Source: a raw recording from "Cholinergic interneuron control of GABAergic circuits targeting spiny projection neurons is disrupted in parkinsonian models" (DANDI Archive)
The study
Cholinergic interneurons release acetylcholine, which acts on GABAergic interneurons that regulate spiny projection neurons. The authors compare this circuit in healthy and Parkinson's-model mice.

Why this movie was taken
It is one of many repeated trials imaging electrically evoked acetylcholine release in control and model mice; it was not chosen for what it shows. This is a model mouse (male C57BL/6, keyword dopamine depletion; mouse 1, slice 4, field 2, trial 3), in a live 280 µm sagittal slice of striatum. Two-photon imaging (920 nm) of GRAB-ACh3.0, a membrane sensor that brightens when it binds extracellular acetylcholine. Left: fluorescence. Right: dF/F against the 3 s before the pulse, black -20% to white +150%. The field is a 50 µm disc; black corners and central dot are unscanned. The clip runs 0 to 12.02 s, 235 frames, about 0.05 s apart. One electrical pulse is logged at 4.95 s, from a bipolar electrode outside the field. Frames are smoothed in space and over three time points, which blurs onset slightly; fine flicker is photon noise. Motion and bleaching are uncorrected. Displayed pixels are 0.13 µm. Any drug in this trial is not clearly stated.

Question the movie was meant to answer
Does the acetylcholine signal change around a single electrical pulse and, if so, when, where, how much and for how long?

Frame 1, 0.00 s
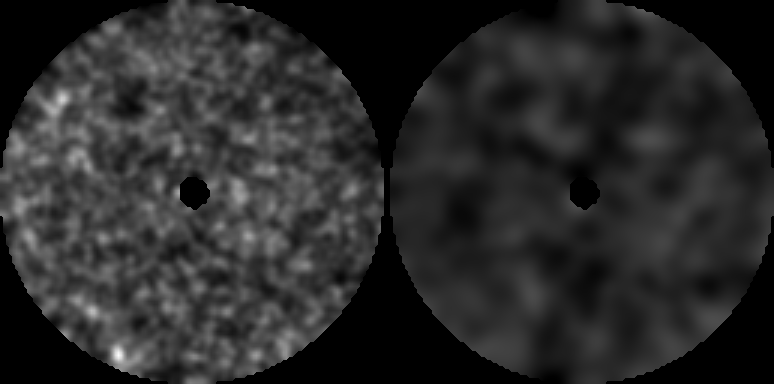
The striatal neuropil is at rest, with GRAB-ACh3.0 reporting only baseline acetylcholine five seconds before the pulse. Cholinergic interneurons are a small percentage of striatal neurons, but their axons branch so densely that release sites are estimated to lie only about 2 µm apart [PMC10611775]. They fire spontaneously, even in slices, and acetylcholinesterase clears what they release quickly, so ambient acetylcholine reflects a balance between the two. Released transmitter drives nicotinic receptors on GABAergic interneurons and dopamine axons, while M2/M4 autoreceptors restrain further release. Losing dopamine removes D2-receptor inhibition of the cholinergic cells, one way this model could alter release.

The sensor sits in the membranes of expressing cells, so its fine, grainy fluorescence across the disc fits tightly packed dendrites, axons and other processes. A few brighter spots are probably membrane-rich or strongly expressing processes, and a small dim patch could be an unlabelled cell body or vessel. The dF/F map averages about 5% above its later reference level, with weak, scattered mottling mostly expected from photon noise, so no release event stands out. The pulse will probably excite cholinergic axons directly, testing how much acetylcholine they release together and how fast it is cleared.

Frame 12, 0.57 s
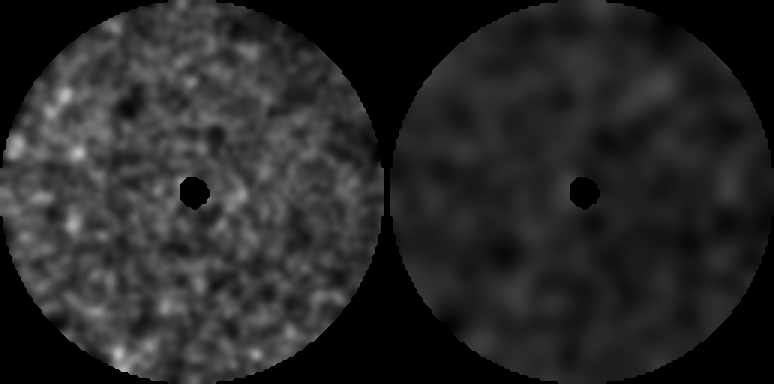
Acetylcholine in this patch of neuropil shows no release event over the first half second. Field-wide dF/F eases from about 5% to 3% above the reference level, a smooth decline that fits sensor bleaching, although a slow fall in tone would look the same. The map's faint patches reshuffle between neighbouring frames rather than brightening, spreading and fading as a release event would, so they are best read as photon noise. Cholinergic interneurons in slices fire slowly and irregularly, at roughly 3-10 Hz [PMC8878708], so some release is probably occurring here. If so, it is too small, brief or unsynchronised among axons to stand out at this sensitivity.

The small dim patch and several of the brighter spots persist, which supports reading them as real structure: a gap in sensor-bearing membrane and membrane-rich or strongly expressing processes. Their steady positions also show that the slice is not moving noticeably.

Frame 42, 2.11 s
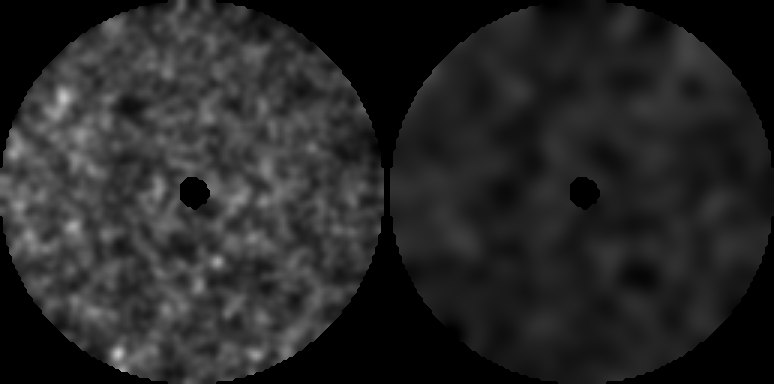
Acetylcholine shows no burst of release through 2.11 s. The dF/F map's faint patches change position without building into a lasting local or field-wide rise, and the field average strays no more than about 2% from a smooth downward course. The sensor dims more slowly than acetylcholine is removed, so a strong, synchronised burst of release would have left a tail across several frames. Its absence argues against large spontaneous co-release here, though not against scattered release from single axons, which photon noise could hide.

Most of this interval precedes the dF/F reference window, which starts near 1.95 s, so it checks that window independently. Resting fluorescence is not quite steady: it has fallen by about 4% since the start, equally in the centre and at the rim. Gradual sensor bleaching is the likeliest cause, since falling acetylcholine tone would also have to decline evenly over the whole field. The dim gap and the brightest membrane-rich spots keep their places, so the same neuropil remains in focus.

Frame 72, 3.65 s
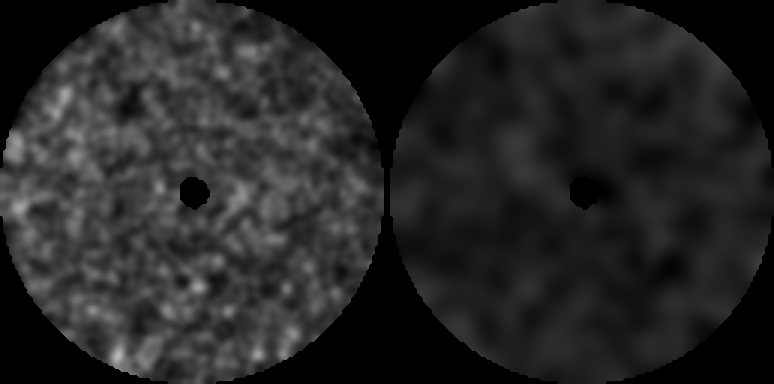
Acetylcholine in this patch of neuropil still shows no detectable change through 3.65 s, 1.3 s before the pulse. No faint patch in the dF/F map holds its place or builds up from moment to moment, and the dim gap and brightest sensor-rich processes stay put.

This stretch lies inside the reference window, so an average near zero is built in. The informative part is that no transient stands out from that average. If the cholinergic interneurons are firing, their axons are probably releasing too little, or too far out of step, to raise acetylcholine visibly across the field. A steady tone, with release matched by acetylcholinesterase, would look just as flat, because dF/F subtracts it. The frames therefore cannot show whether dopamine loss has raised or lowered resting acetylcholine in this mouse. They do suggest that the pulse will arrive without a large recent release event to depress the terminals or occupy the sensor.

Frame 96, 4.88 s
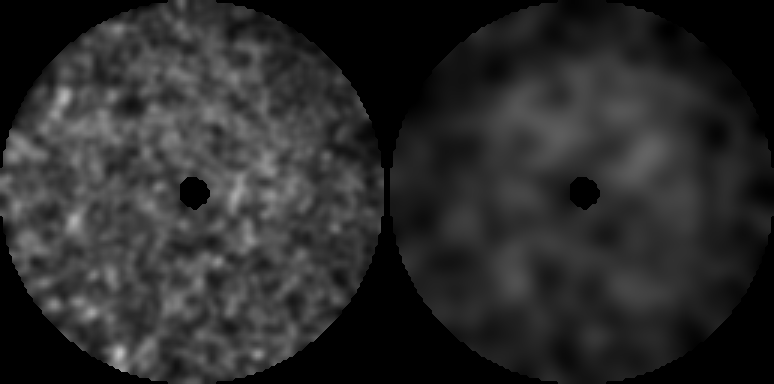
Acetylcholine is probably still at its resting level here, just before the logged 4.95 s pulse, although the sensor map has begun to brighten. The neuropil stays flat through 4.83 s. At 4.88 s, dF/F is up by roughly 10-20% across the inner field and by about 45% at its brightest, which is broader and stronger than any earlier mottling. The three-point smoothing mixes in the next frame, whose scan includes the pulse. Had release truly begun by 4.88 s, the same smoothing would have lifted the 4.83 s frame as well, and it did not. The rise shown here therefore belongs to the evoked response, and spontaneous release just before the pulse is not needed to explain it.

The outer rim remains near baseline. That need not mean release starts centrally: a disc with an unscanned centre suggests a spiral scan, so the rim may have been sampled before the pulse and the interior after it. The stronger patches could reflect nearby release sites, uneven sensor or noise. A direct axonal response fits this timing, although recruitment through other striatal inputs cannot be excluded.

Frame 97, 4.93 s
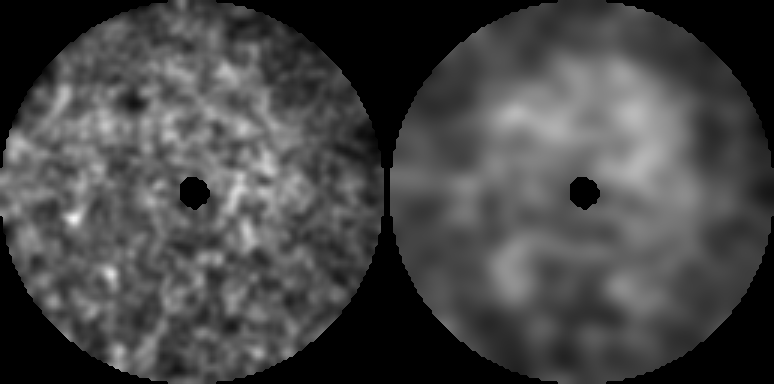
Cholinergic axons have now released acetylcholine across this patch of neuropil in response to the pulse. Within about 50 ms, dF/F across the inner field climbs from roughly 10-20% to 50-60% on average, with patches near 90-100%. The rim has begun to rise too, to about 20-25%, which strengthens the link to the pulse. The step is softened by the three-point smoothing, so in the interior the sensor probably jumped close to its full response within this single scan.

Many axons probably fired almost together, so their varicosities released transmitter across the whole field. GRAB-ACh3.0 takes time to respond, so free acetylcholine may already be peaking or being broken down by acetylcholinesterase. The tissue itself also shifts by about half a micrometre at the pulse, too little to brighten the whole field but enough to alter fine detail.

The strongest patches lie near those at 4.88 s, but smoothing shares data between these frames, so this is only weak evidence for local release hotspots. The rim's lag still fits scan order at least as well as outward spread. The dim gap stays dark in the fluorescence, as expected where sensor-bearing membrane is scarce.

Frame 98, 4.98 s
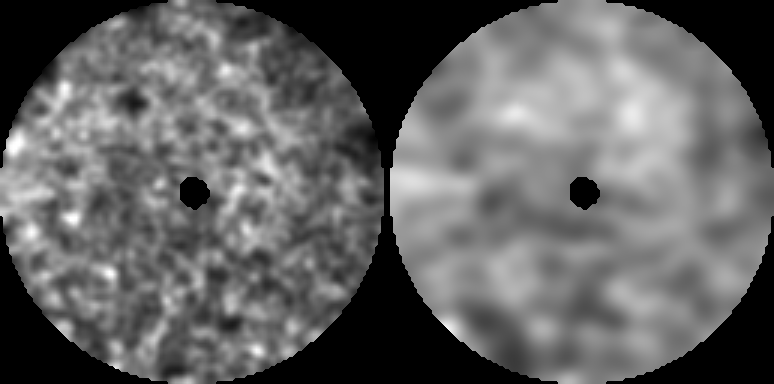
Acetylcholine is now reported across almost the whole patch of neuropil, with the rim largely catching up with the interior. Over about 50 ms, dF/F at much of the rim climbs from roughly 10-35% to 50-90%, reaching about 125% along one edge, while the area around the centre gains much less. This favours near-simultaneous release from many cholinergic axons, with the rim's lag coming from scan order, over a wave spreading outward; at this sampling, the frames cannot fully exclude fast spread. Field-wide dF/F averages about 74%, and acetylcholinesterase is probably already clearing transmitter.

Two strong interior patches persist, now near 120-140%, but a curved patch from 4.93 s no longer stands out and dimmer pockets remain near 30-40%. Uneven release is possible, but sensor density and photon noise could produce the same patchiness. The slice now sits about 0.6 µm from its pre-pulse position, which can sharpen or shift patches at their edges but does not create the field-wide rise.

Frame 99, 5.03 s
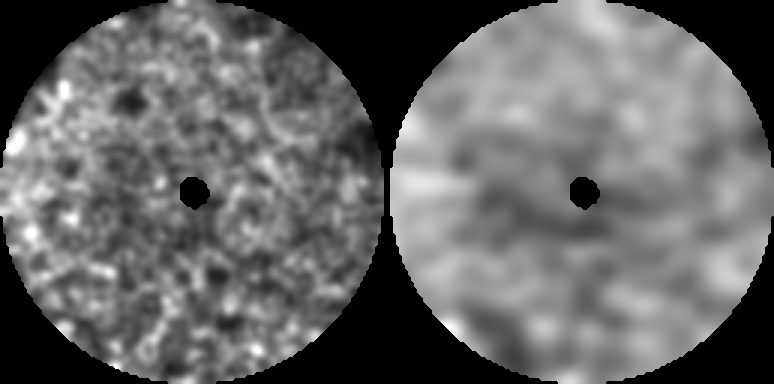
Acetylcholine signalling in this patch is probably at or just past its peak, with release largely over and clearance starting to show. Field-wide dF/F averages about 77%, barely above the moment before, because interior and rim are moving in opposite directions. Across much of the interior the sensor has stopped brightening and begun to dim: the two strongest patches fall from about 130% to 105-115%, and neuropil around the centre slips to roughly 30-55%. Parts of the rim are still gaining, to about 80-105%. A rim running one frame behind fits scan order again.

The sensor can dim only after acetylcholine has fallen, so acetylcholinesterase has probably already removed much of the free transmitter. This is only one step, however, and smoothing blunts it.

The two patches persist, but smoothing shares data with 4.98 s. The weaker centre is probably not explained by being scanned tens of milliseconds later; less local release or weaker sensor response are possible.

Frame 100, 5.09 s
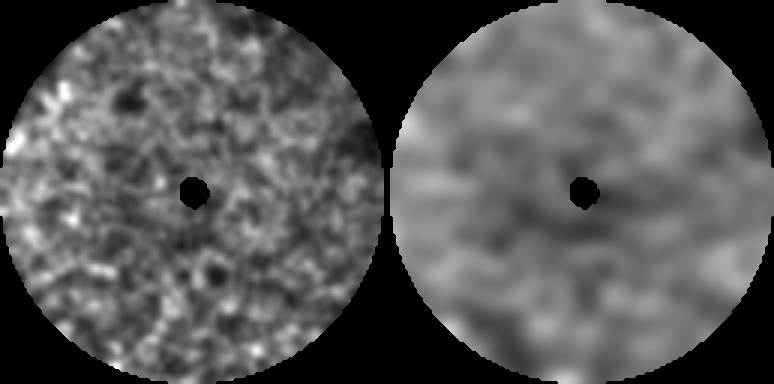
Acetylcholine is now being cleared faster than it is released throughout this patch, confirming the decline that was tentative at 5.03 s. The sensor dims in both interior and rim: field-wide dF/F falls from about 77% to 60%, and the area around the centre from about 30-55% to 20-40%. The bright strip beside the rim drops from near 130% to about 85-95%. The rim's later turn again fits scan order.

Such widespread dimming suggests one brief, synchronised release, with no sustained firing visible, after which acetylcholinesterase removes free transmitter and GRAB-ACh3.0 unbinds. Losing nearly a quarter of the signal in 50 ms means the sensor itself must let go of acetylcholine within a few tenths of a second or faster in this slice.

The stronger patches and weaker centre keep their relative rank, favouring stable differences in local release or sensor response, although smoothing still shares data between frames.

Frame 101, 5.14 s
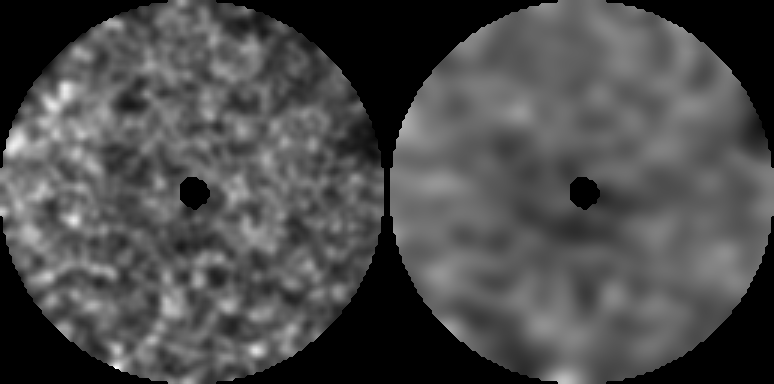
Acetylcholine's signal keeps falling across the whole patch, with no sign of a second release. Over 50 ms, field-wide dF/F drops from about 60% to 46%, with much of the neuropil now at 40-55%, and the weakest area around the centre falls to about 10-25%. Rim and interior now dim together, so clearance looks field-wide.

Losing about a quarter of the signal again implies a decay time of very roughly 0.2 s if it continues. Free acetylcholine has probably largely gone, hydrolysed by acetylcholinesterase, leaving sensor unbinding to set much of this rate. M2/M4 autoreceptors could be restraining further release, but the frames cannot show that.

The weak centre and a stronger interior patch persist, and this frame's smoothing window no longer overlaps that of 4.98 s. A lasting pattern is therefore better supported, though all dF/F values share one baseline, so uneven resting fluorescence or sensor response could produce it as readily as uneven release.

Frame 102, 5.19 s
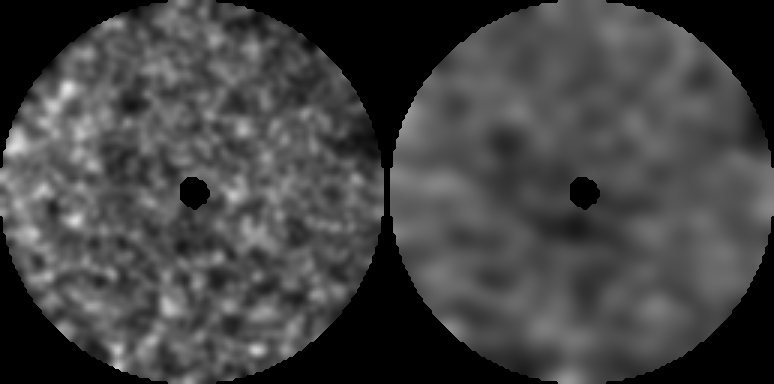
Acetylcholine's signal is still falling across the whole patch about a quarter of a second after the pulse, with no second wave of release. Much of the neuropil drops from roughly 40-55% to 30-43% dF/F, and a strong interior patch dims from about 70% to 55%. The fractional loss is again just under a quarter, so the decay time of very roughly 0.2 s still holds. That steady fraction suits one dominant process, probably sensor unbinding after acetylcholinesterase has removed most free transmitter, although slow clearance of residual acetylcholine would look similar.

The weakest pockets around the centre are already near 0-10%, close to baseline. They probably reach it first because their response was smaller, rather than because clearance is faster there. Nicotinic drive to GABAergic interneurons has probably ended before this signal does, since the sensor outlasts the transmitter; the frames do not show those cells' responses.

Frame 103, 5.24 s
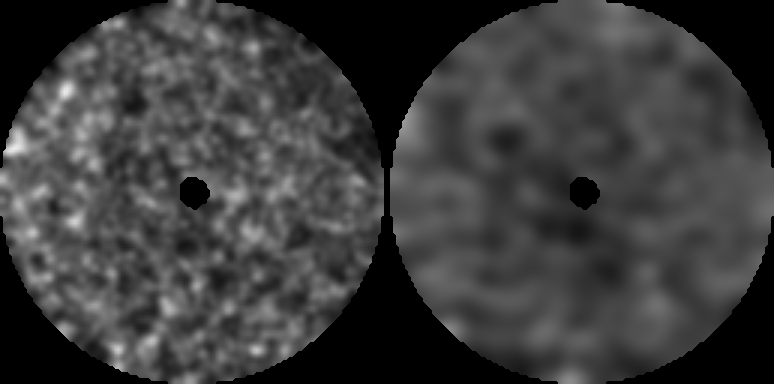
Acetylcholine's signal keeps decaying across the patch, and no secondary release interrupts it. Much of the neuropil falls from roughly 30-45% to 20-35% dF/F, and the stronger patch above the centre from about 55% to 40%. Typical neuropil is now at about a third of its peak roughly 0.2 s after it, which fits the earlier decay estimate without clear evidence yet of a slow tail.

Stronger and weaker areas fade together while largely keeping their rank, as expected if acetylcholinesterase and sensor unbinding act similarly throughout. Transmitter spreading from strong into weak areas should instead make the weak ones hold up or rise, and they do not visibly do so, though noise could hide a small effect. A very dark edge patch at 5.19 s moves back toward its surroundings; because the sensor is dim there, this is probably noise rather than renewed release.

Further cholinergic firing could follow through local circuits, but none is resolved here.

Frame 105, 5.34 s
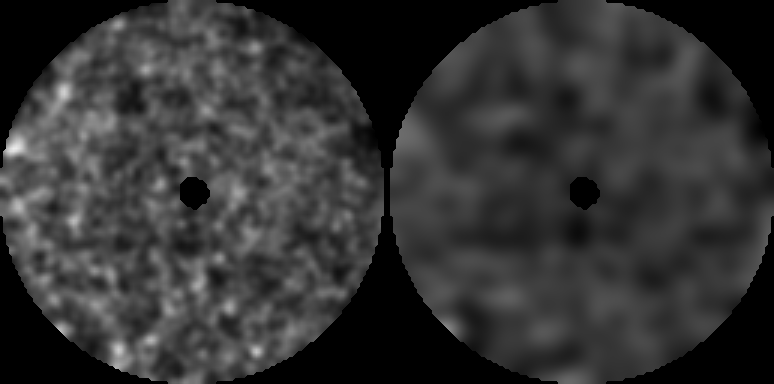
Acetylcholine's signal is approaching its resting level but has not fully reached it, about 0.4 s after the pulse. Most neuropil slips from roughly 20-35% to 10-25% dF/F in 0.1 s, with no field-wide rebound. That loss still fits a decay time near 0.2 s, so no slow component, such as lingering release or poorly cleared transmitter, is needed yet.

One of the two strongest interior patches still stands out, near 25-30%, and the weak pocket beside the centre and a brighter strip at the rim persist, so the neuropil keeps much of its uneven response as it fades. Other small pockets and streaks at this amplitude could be photon noise, and show neither local clearance nor new release.

In slices from other mice, a spike in one cholinergic interneuron can silence its neighbours for about 300 ms through GABAergic interneurons [PMC7547109]. Such a pause would lower tonic release and might pull the sensor below baseline, but it would fall largely within this decay, which would hide it; no field-wide undershoot is visible.

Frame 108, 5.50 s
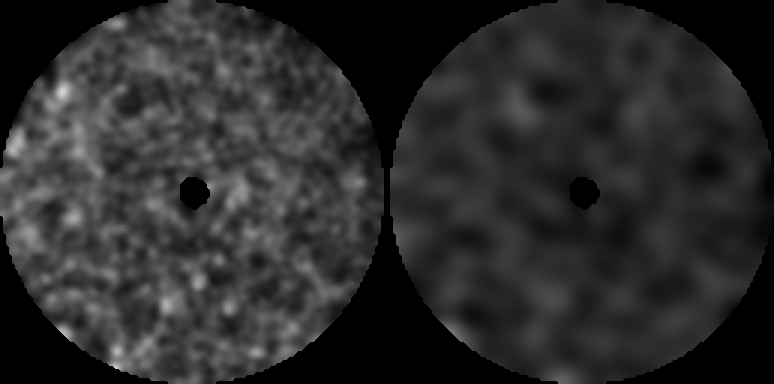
Acetylcholine's signal has nearly returned to rest about 0.55 s after the pulse, with no renewed release across the field. Most neuropil slips from roughly 10-25% to 0-15% dF/F over 0.16 s. Losing about half in that time still fits a decay of about 0.2 s, so acetylcholinesterase has probably kept pace with the single burst, leaving little transmitter to linger. A small residual or slightly raised tone could hide in the last few percent.

The strongest interior patch does not follow this course: it holds near 30% while its surroundings fall. Lingering or renewed release from a few varicosities there is possible, but the excess is little beyond the largest noise patches, and the slice still sits about 0.4 µm from its pre-pulse position. The weak pocket beside the centre blends more into its surroundings, as expected if it simply had a smaller response. A new pocket between centre and rim dips below baseline, but it is local and brief, so photon noise explains it better than reduced tonic release. With the signal still above baseline overall, a cholinergic pause is neither shown nor excluded.

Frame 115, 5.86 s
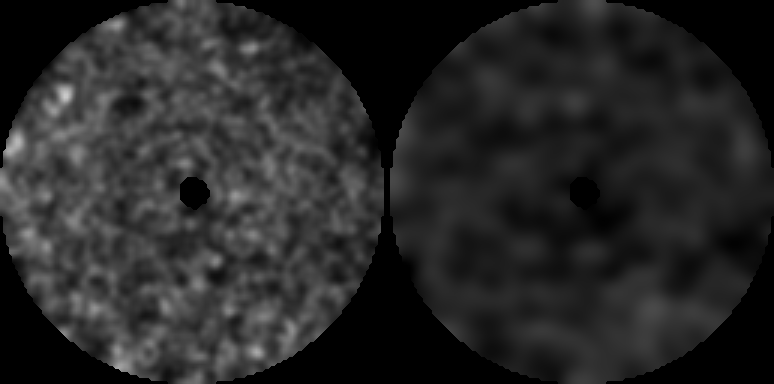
Acetylcholine's signal has almost returned to rest about 0.9 s after the pulse, but not completely. Field-wide dF/F has faded from about 8% to 2%; because resting fluorescence has been drifting steadily down, that leaves the sensor about 4% above the level expected here. A decay time of 0.2 s from a peak near 77% would leave only about 1%, so a small slower component is likely. It could be a little acetylcholine lingering in the tissue, a slower phase of sensor unbinding, or weak asynchronous release after the burst; a single recording cannot separate these. Nothing rebounds.

The slice still sits about 0.3 µm from its pre-pulse position, though the dim gap and brightest sensor-rich processes remain in view. Neuropil around the centre looks slightly darker than the rim, with pockets near -10 to -15%, but those pockets move within a few frames and are no evidence for a cholinergic pause. A small spot below the centre brightens for about 0.1 s, partly through shared smoothing; release from a few varicosities is possible, but photon noise is likelier.

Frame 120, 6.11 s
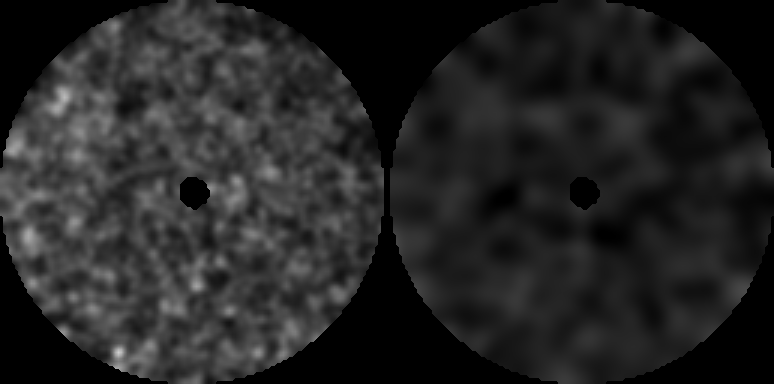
Acetylcholine's signal loses its last few percent between 0.9 and nearly 1.2 s after the pulse, with no second release. Field-wide dF/F eases from about 2% to -1%, which leaves the sensor only about 1% above its drifting resting level. The dark pockets, some near -15 to -20%, shift or fade within a few frames, so photon noise explains them better than local loss of transmitter.

Little evoked signal remains to mask a fall in tone, yet the sensor shows no field-wide dip. This argues against a large, lasting fall in measurable acetylcholine, but not against a pause: resting acetylcholine may be too low for its loss to register, since this sensor responds in the micromolar range [PMC13174615], or a pause may have ended while the sensor was still decaying. A pause may also have been weak, because in one study dopamine loss abolished GABAergic inhibition of the cholinergic interneurons that also use GABA [PMC5897332].

A faint streak of neuropil below the centre brightens by up to about 20% near 6.0 s and has weakened by 6.11 s. Spontaneous release along a few axons is possible, but noise patches elsewhere reach the same size.

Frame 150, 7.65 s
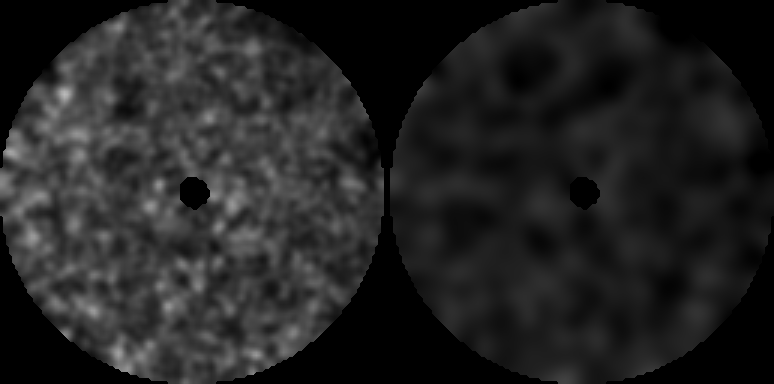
Acetylcholine reaches its resting level by about 6.3 s, 1.3 s after the pulse, and stays there until 2.7 s after it, with no delayed release or rebound. A small patch beside the centre at 6.37 s is not in the same place at 6.63 s, and a darker stretch near the rim at 7.14 s is gone by 7.40 s, so photon noise explains both better than local release or loss of transmitter.

Cholinergic interneurons that pause can fire again together in a rebound. With a decay near 0.2 s, a rebound as large as the evoked release would leave a visible tail, and even one of a few percent across the field should show; none does, though scattered firing could go undetected. The map averages about 3% below zero by the end of this stretch, but it is still following the same gentle downward course as before the pulse. Bleaching therefore explains it better than lowered tone.

The tissue has drifted back to its pre-pulse position, and the dim gap and brightest sensor-rich processes remain recognisable. Whether the terminals have recovered their releasable transmitter cannot be judged without a second pulse.

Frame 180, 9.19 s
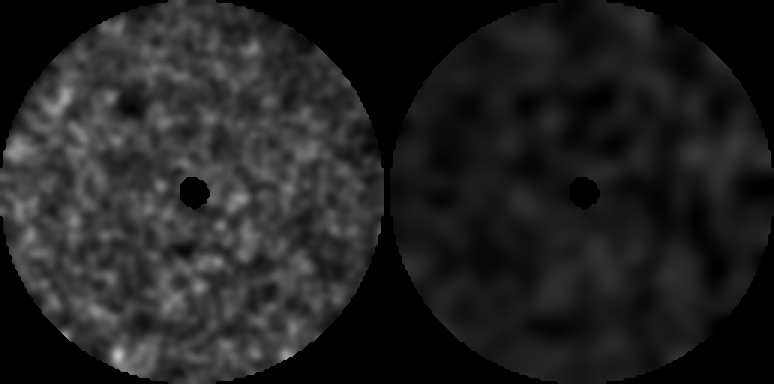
Acetylcholine shows no visible change from 2.7 to 4.2 s after the pulse, so the single evoked release still has no late sequel. A faint bright patch between centre and rim at 7.91 s is gone by 8.17 s, and a dark pocket beside the centre at 8.94 s is gone by 9.19 s, so neither builds or fades as release or lost tone should; photon noise is the likelier cause.

Field-wide dF/F slides from about -3% to -4.5%. It does so smoothly and began before the pulse, whereas cholinergic pauses usually last well under a second, so slight bleaching suits it better, although a slow fall in tonic firing cannot be excluded. Cholinergic interneurons may well be firing by now, but scattered release cleared by acetylcholinesterase would probably be too small to resolve here. The dim gap keeps its place, so focus drift is unlikely to be hiding a change.

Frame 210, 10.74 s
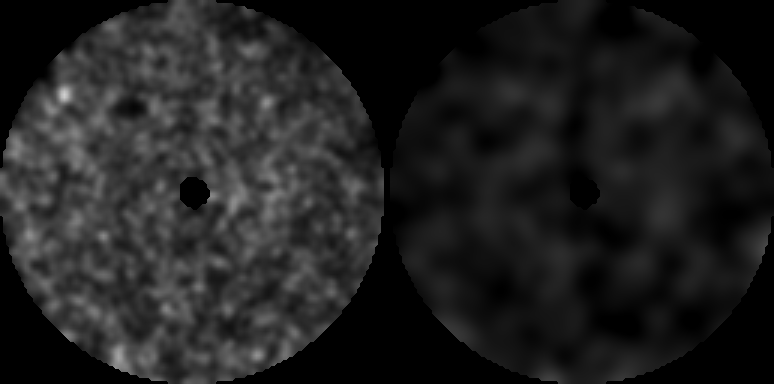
Acetylcholine stays at its resting level from 4.2 to 5.8 s after the pulse, with no late release or sudden loss of tone. A spot between centre and rim at 9.71 s is gone by 9.97 s, and a dark pocket near the rim at 9.71 s is no longer there at 10.22 s, so photon noise explains both better than firing of single cholinergic axons.

Neuropil near one side of the rim can look faintly brighter at single moments, but averaged over this stretch every side of the rim lies within about 1% of the rest of the field. Sustained local release is therefore not supported.

The field's small negative offset deepens slowly, from about -4.5% to between -5.5 and -6%, at roughly the pace seen since 6.5 s. Gradual bleaching fits that steady, field-wide course better than a change in cholinergic firing. The dim gap and a bright membrane-rich spot remain, confirming that the same neuropil is being sampled.

